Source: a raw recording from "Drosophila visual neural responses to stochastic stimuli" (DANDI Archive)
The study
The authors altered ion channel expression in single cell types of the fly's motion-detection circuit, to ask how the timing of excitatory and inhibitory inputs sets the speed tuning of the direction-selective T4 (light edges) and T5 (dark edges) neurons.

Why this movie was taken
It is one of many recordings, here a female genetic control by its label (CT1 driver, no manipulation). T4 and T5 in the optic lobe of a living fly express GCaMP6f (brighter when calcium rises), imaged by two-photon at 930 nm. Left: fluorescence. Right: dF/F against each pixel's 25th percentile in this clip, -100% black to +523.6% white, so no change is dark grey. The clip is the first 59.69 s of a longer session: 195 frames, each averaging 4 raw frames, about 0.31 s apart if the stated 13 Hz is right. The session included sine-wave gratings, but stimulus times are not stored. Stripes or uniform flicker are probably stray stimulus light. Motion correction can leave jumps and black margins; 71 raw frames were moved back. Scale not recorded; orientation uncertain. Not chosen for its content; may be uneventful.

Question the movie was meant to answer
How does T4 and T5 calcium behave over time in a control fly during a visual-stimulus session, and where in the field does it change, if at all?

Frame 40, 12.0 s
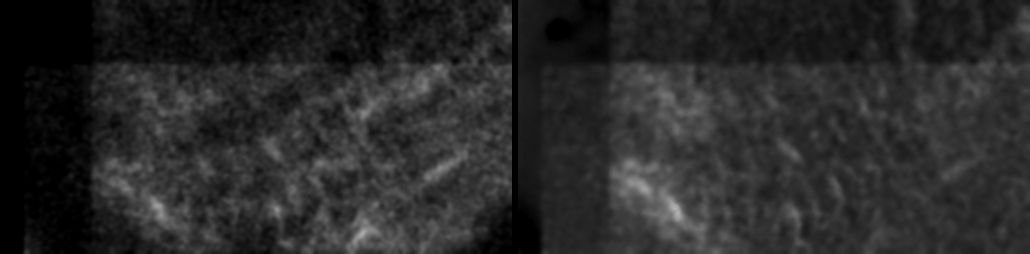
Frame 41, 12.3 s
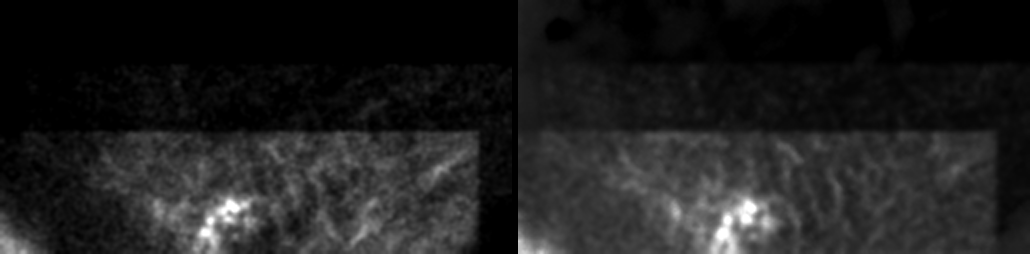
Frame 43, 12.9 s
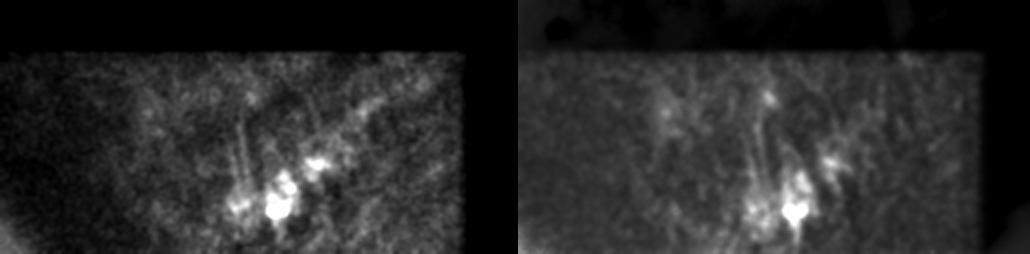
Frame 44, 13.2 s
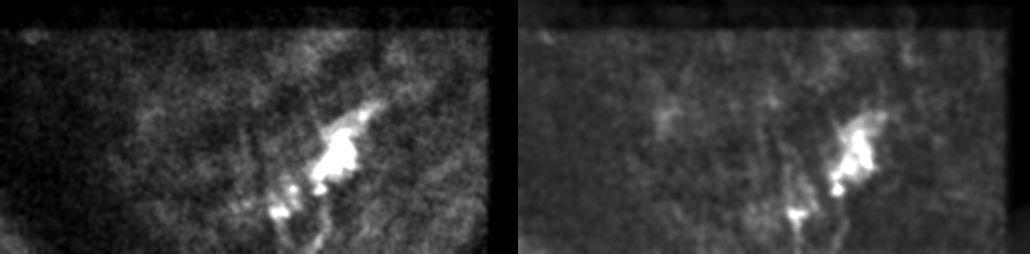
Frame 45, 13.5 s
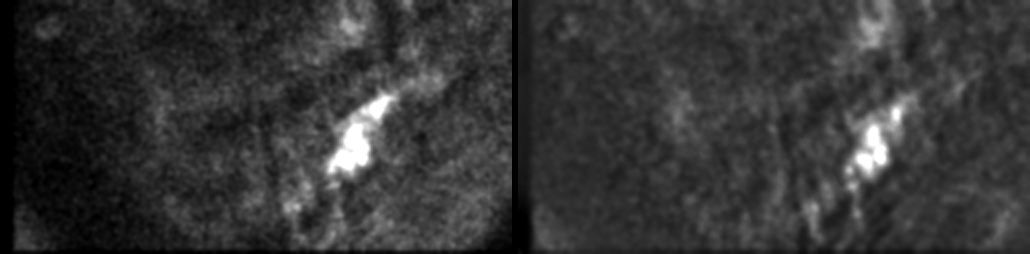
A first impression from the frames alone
The last bout repeats the 9-11 s bout about 48-49 s later, suggesting a closed stimulus cycle whose next inward wave falls just after the clip ends. Seen: from 8.9-9.2 s the outer end of the bent process and the straight bundle brighten, then glow appears in the upper outer neuropil and at the far end of the upper band (10.2-11.7 s). From 57.2 s the same set returns: bent-process cluster, the bundle in almost the same place, then an upper outer patch and upper strands at 59.7 s. Wave onsets within each same-direction pair are also about 12 s apart (11.7 and 24.0 s; about 33.5 and 45.5 s). Inference: four epochs of about 12 s make one cycle, so the 9-11 s activity is a prelude to the inward wave rather than a separate event. The notes record the resemblance but not this prediction: an inward wave along the lower row at about 60-61 s.

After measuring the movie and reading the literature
Fly motion-cell activity repeats every 49 seconds
The calcium activity at the end of this one-minute clip repeats activity seen about 48.6 seconds earlier, and five other flies show much the same delay, so all six were probably shown the same timed visual stimulus; the wave forecast for just after this clip could not be seen in this fly.

T4 and T5 neurons are retinotopic, so an edge crossing the screen should sweep calcium across their arbors. This clip contains four sweeps, two one way and then two back. Before the first, from 9 to 11.7 s, scattered structures brighten: the outer end of a bent process, a straight bundle, and upper-left neuropil. The reader claimed that the same set returns from 57 s and that another sweep would follow the clip's end.

That sweep cannot be tested in this fly: the clip stops at 59.7 s. What can be tested is the return, and it is there. Four of four regions measured rise again 48.4 to 49.2 s later. The last ten frames match best at frame 28, a lag of 48.6 s (0.22 against 0.16 elsewhere; 0.28 against 0.13 without borders). Against this, the left half alone prefers the reverse light sweep, the match needs slow drift removed, and relative strengths change between bouts.

Five more flies settle most of the cause. Sweep direction follows the same order in 24 of 24 sweeps across six flies, 23 significantly. The first and third brightenings are 48.0 to 49.4 s apart in all six. The last bout picks the first bout in five of six flies on the whole field, with one tie, and in six of six without borders, one narrowly; four of twelve half-fields disagree. The combined score is far above chance without the main movie (p 0.0002). Spontaneous activity or registration faults would not be shared like this.

The forecast sweep is clear in one fly only. In rec_15982201 two successive onset patches relight at frames 194 and 195, exactly 158 frames after 36 and 37. A second fly is suggestive, but its signal is no larger than in its 24 s sweep; three show nothing, their clips ending too early.

I infer a scripted block of light and dark edges in two opposite directions, about 12.1 s each. Polarity, direction and closure beyond the fifth epoch's first 3 s are untested, hence 'partly supported'.

Processing is unlikely to be the source. Averaging four raw frames only limits timing to 0.31 s; seconds assume 13 Hz, but the 158-frame lag does not. I measured the fluorescence panel, not the clip-based dF/F. Cutting at 60 s hides the outcome.

PMC13211874 reports that T4/T5 recordings always open with moving light and dark edges. The source paper could not be opened. The finding is real but ordinary: it recovers part of a schedule the experimenters already knew.

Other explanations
1. Any light edge or brightening gives this bout whatever its direction. For: main's left half and the right halves of rec_15982274 and rec_15982426 prefer the 33-34 s reverse-direction bout, and rec_15982426 ties whole-field. Against: 6 of 6 flies prefer the first bout with borders removed, and in rec_15982201 the same-direction wave's own first patches relight. Probability 0.07.
2. A longer or shuffled script whose epoch 5 starts like epoch 1. Independent per-fly shuffling is excluded by the shared order; a fixed longer list (for example, one with other directions later) is not. A qualification of the main explanation, about 0.3.
3. Spontaneous activity or fly movement. Against: same timing in six of six flies. Below 0.01.
4. Motion-correction artefact. Against: the record lists no shifted frames for rec_15982274 and two for rec_15982669, and both show the lag; removing borders strengthens rather than destroys the match. Below 0.02.
5. Edge effect of short overlap at long lags. Against: the fixed-length 10-frame sliding test gives the same lag. Below 0.02.

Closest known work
Nearest, PMC13211874 (opened): T4/T5 recordings 'always started by showing ON and OFF edges moving into four directions', used for automated ROI selection, at 20 deg/s. Same: an opening light/dark-edge block for T4/T5 imaging, which would give travelling waves at fixed times. Differs: another paper's protocol, four directions; here only two opposite wave directions appear before the repeat, and edges are inferred. Left as new: only the recovered timing (about 12.1 s epochs, return at about 48.6 s) for these particular files.
PMC8769539 (opened): ON and OFF edges in four directions for ROI selection; T4/T5 retinotopically organised. Same principle; no such raw time course in the passages read.
PMC5047565 (opened): T4/T5 terminals imaged with gratings; no edge cycle in the passages read.
PMC8371135 (opened): inputs to T5; the passage found does not cover such a block.

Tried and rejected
Map correlation without baseline removal: dominated by drift, no match in main. Lagged mean with shrinking overlap: the bout lag peaks at 48.6-49.8 s in five flies but at 16 s in rec_15982426, and frame number varies with lag, so it was replaced by the fixed 10-frame test. Hand-placed onset patches in rec_15982669 and rec_15982426: no detection by the clip's end; the first also missed its own first wave. Automatic onset patches: full pass in 1 of 6, partial in 2, fail in 3; for the three failures the aligned early frame (34-36) is before their wave onset, so they test the prelude and count weakly against an exact repeat. Control windows at 16-20, 28-32, 38-42 and 51-55 s mostly had too few active columns to score, but 4 of 24 gave p<0.05 trends (main 51-55, 8 columns; rec_15982669 38-42; rec_15982942 16-20), so a trend in a few columns alone is weak evidence (three listed reach p<0.05, rec_15982274 38-42 does not). Main lower-row outer ROI in the last frames: no wave yet (0.16).

